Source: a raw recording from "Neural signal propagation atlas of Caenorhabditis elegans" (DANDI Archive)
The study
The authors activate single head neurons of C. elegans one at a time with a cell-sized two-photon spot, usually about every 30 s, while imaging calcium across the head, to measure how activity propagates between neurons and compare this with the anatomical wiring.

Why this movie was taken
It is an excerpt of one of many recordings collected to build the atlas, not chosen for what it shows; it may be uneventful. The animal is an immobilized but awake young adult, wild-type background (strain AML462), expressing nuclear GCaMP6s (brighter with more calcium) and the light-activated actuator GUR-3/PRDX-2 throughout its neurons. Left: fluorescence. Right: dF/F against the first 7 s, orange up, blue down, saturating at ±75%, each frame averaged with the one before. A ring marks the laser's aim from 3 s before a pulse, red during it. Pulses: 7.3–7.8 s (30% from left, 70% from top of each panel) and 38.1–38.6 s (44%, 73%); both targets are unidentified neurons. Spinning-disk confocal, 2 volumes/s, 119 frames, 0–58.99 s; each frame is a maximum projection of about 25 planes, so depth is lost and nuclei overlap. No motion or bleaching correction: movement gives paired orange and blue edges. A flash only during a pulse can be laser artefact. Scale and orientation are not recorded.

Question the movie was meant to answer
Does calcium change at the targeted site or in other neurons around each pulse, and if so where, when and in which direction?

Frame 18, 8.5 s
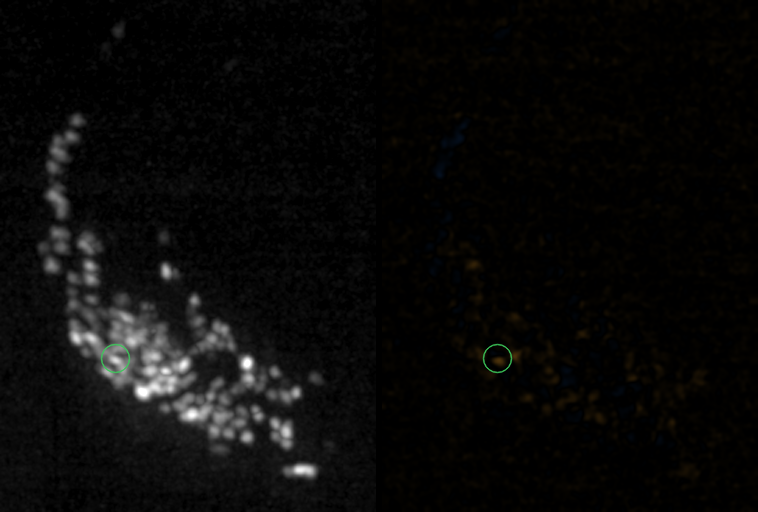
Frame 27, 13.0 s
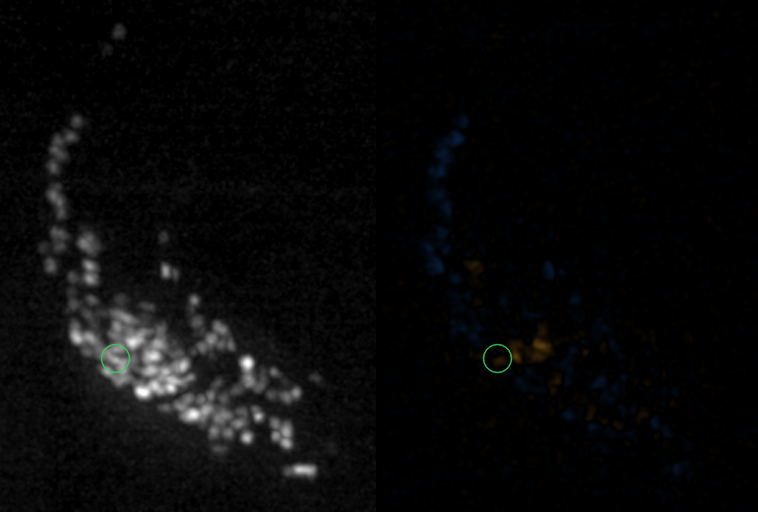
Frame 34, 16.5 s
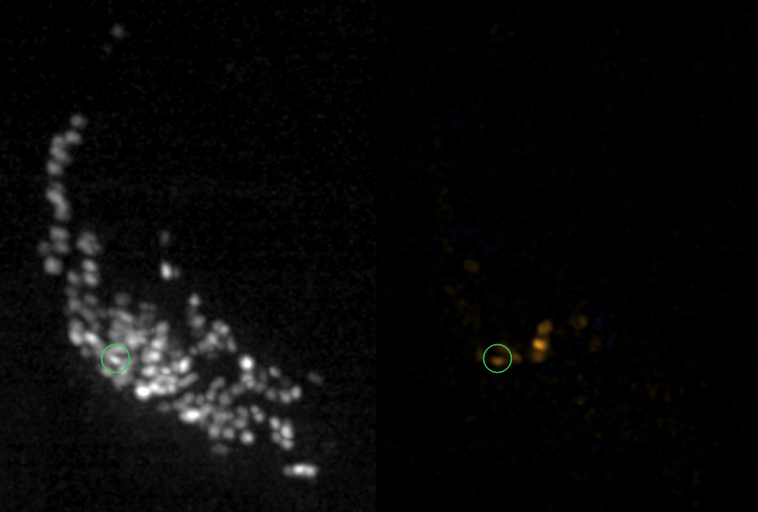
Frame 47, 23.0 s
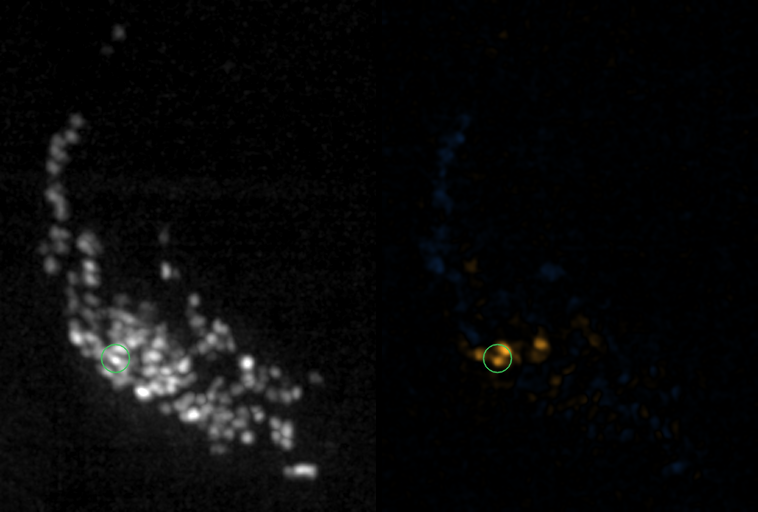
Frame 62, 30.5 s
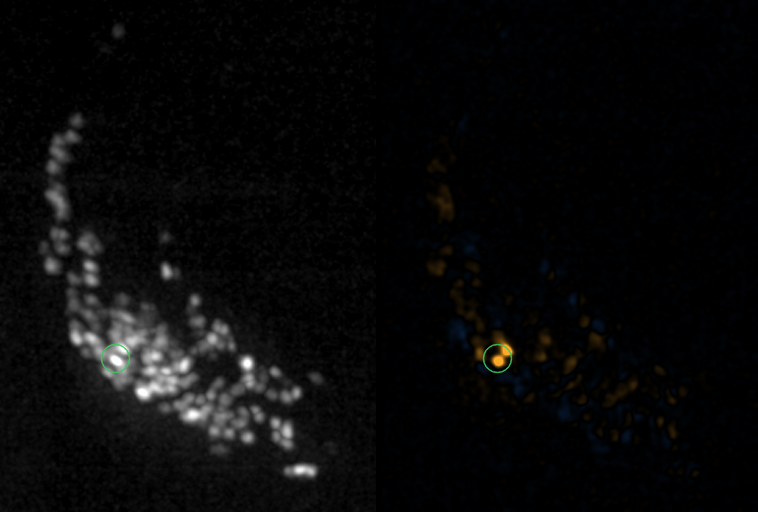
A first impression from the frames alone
Calcium ramps for about 20 s and stays high for over 30 s more after a half-second pulse. Seen: a small rise remains after the flash. It roughly doubles between 13 and 16.5 s, reaches the display limit by about 27 s, and is still compact and bright at 59.0 s. The cord swings through focus many times in that period without removing it. Established: GCaMP6s decay alone does not hold a signal this long, so calcium entry must continue or removal must be slow. Inference: the membrane may have a self-sustaining depolarized state, peroxide may linger on GUR-3, laser damage may have impaired calcium homeostasis, or a spontaneous state change may have coincided with the pulse. The display limit hides any slow change at the top.

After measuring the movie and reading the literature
Neuron at laser site climbs slowly, stays bright
After a half-second laser pulse, a worm neuron at the aimed spot brightened over about 20 seconds and stayed bright to the end of the one-minute movie; long responses also followed the laser in three of five other animals, but whether the laser drove this neuron directly is not settled.

Needed but not runnable: tracking in the raw volumes, repeats of this pulse on this neuron, unstimulated and actuator-free recordings, and anything past 59 s. So cause and mechanism are untested.

Seen in one nucleus of one animal: at the first aim it brightens slowly and stays bright. It passes half its final height 13.7 s and 90% 19.7 s after pulse onset and is at 93% of peak in the last 9 s. Its brightest point stays put and drift is below 1 px. A ramp fits better than a step.

Could the processing make it? The dF/F panel averages two frames, too little for a 20 s ramp, and my trace comes from the unaveraged left panel. That panel clips the core, but unclipped edge pixels show the same climb and plateau. The depth projection and 3-plane smoothing can merge stacked cells, so identity is uncertain. The excerpt gives only 7 s of baseline and hides the end.

Two measurements weaken the simplest reading. The rise directly after the flash is marginal (z 2.1-3.4 depending on the window; eighth of 72 by size). And a dim spot X about 22 px away, lit in the flash, responds at once and steadily, then fades. Q also peaks before the target plateaus, and U and W rise with it. The laser may have driven this nucleus directly, or cells around it that relayed the activity.

The link to the laser is firmer. Over six animals, 8 of 12 aimed nuclei gain more than 0.3 at 12-20 s, against 13 of 59 near and 32 of 745 far; when the pulse went elsewhere, the other target did so in 0 of 12. Some far nuclei do show long elevations (6 of 370), which may be downstream or spontaneous.

Long responses are not peculiar to this neuron: 3 of 5 other first targets (ASHL, RIG, AWAL) stay above half for at least 20 s. Slow onset is rarer: 2 of 5 (ASHL, RMER); RIG and AWAL rise fast; CEPV does not respond clearly. No other first target combines a slow ramp with a plateau to 59 s, so this is an extreme case in a small sample.

The nearest published match I opened is light-evoked calcium of 10-15 s in I2 and about 30 s in PHA (PMC9521893). The source names the autoresponse and works on a 30 s timescale; I found nothing there on longer ones. The GUR-3 mechanism is unknown, so slow actuator signalling is an inference. If such responses are common, they overlap the next pulse, which these six clips suggest but do not establish.

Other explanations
1. Relay: X, Q or other cells respond first and drive this nucleus by synapse or peptide. 35%. For: X is immediate, Q earlier. Against: both are near baseline by about 36 s while this nucleus stays flat, so they would have to trigger rather than sustain it.

2. Laser spill or depth overlap: several cells lit at the aim, so the true target is unclear. 30% (not exclusive of 1). For: the flash has a lobe at X; nuclei within 30 px exceed 0.3 more often (13 of 59) than far ones (32 of 745). Against: flash light there may be scatter.

3. Spontaneous event coinciding with the pulse. 10%. For: 7 s of baseline, no unstimulated recording; 6 of 370 far nuclei also show long elevations after pulses. Against: sham result 0 of 12.

4. Self-sustaining (bistable) membrane state. 10%. For: flat plateau. Against: a ramp fits better than a step. The end is not seen.

5. Laser damage to calcium handling. 8%. For: no recovery by 59 s. Against: RIG, AWAL and ASHL recover or begin to. Not testable in this clip.

6. Focus, drift or a nucleus moving in. Under 3%.

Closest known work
Nearest: PMC9521893 (opened in passages): light-evoked calcium lasts 10-15 s in I2 and about 30 s in PHA, likened there to ASH. Same: long, cell-dependent light responses. Differs: native receptors, GCaMP3, PHA's light response does not need PRDX-2.

PMC10632145 (opened in passages): same data and pulses; autoresponses described, persistence past 30 s not discussed where I read.

PMC11228852, TWISP (opened in passages): same strain and 0.5 s 850 nm pulses; Fig. 8 plots activity around pulses every 30 s; says the GUR-3 mechanism is unknown and that its transients resemble odour responses in rise and fall time.

PMC10980225 (opened in passages): models worm neurons and cites bistable responses; no tens-of-seconds calcium after a pulse found there.

PMC6602206, PMC7704255 (not opened): RMD, plateau potentials in the listing.

Left as new: only the combination of a 20 s climb and a plateau to the end of the clip in one unidentified nucleus.

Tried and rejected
Focus or drift: rejected. Clipping as cause of the plateau: rejected with unclipped skirt pixels. Single-step switch: fits worse than a ramp.

Withdrawn: my statement that slow rises occur at 4 of 5 other first targets (RIG and AWAL rise fast), and the rank-sum p value, which leaned on weak cases such as CEPV and treated ranks as independent; the counts and sham test of a check replace it. RMER's 0.5 s duration in a check is an artefact of alternating frames; 13-frame smoothing gives 17.5 s.

Ring pixels were interpolated; U stays bright after the ring moves at 35 s. The second target's weak late rise (+0.20-0.27) is not relied on. X was not among the 72 segmented nuclei and was measured separately.

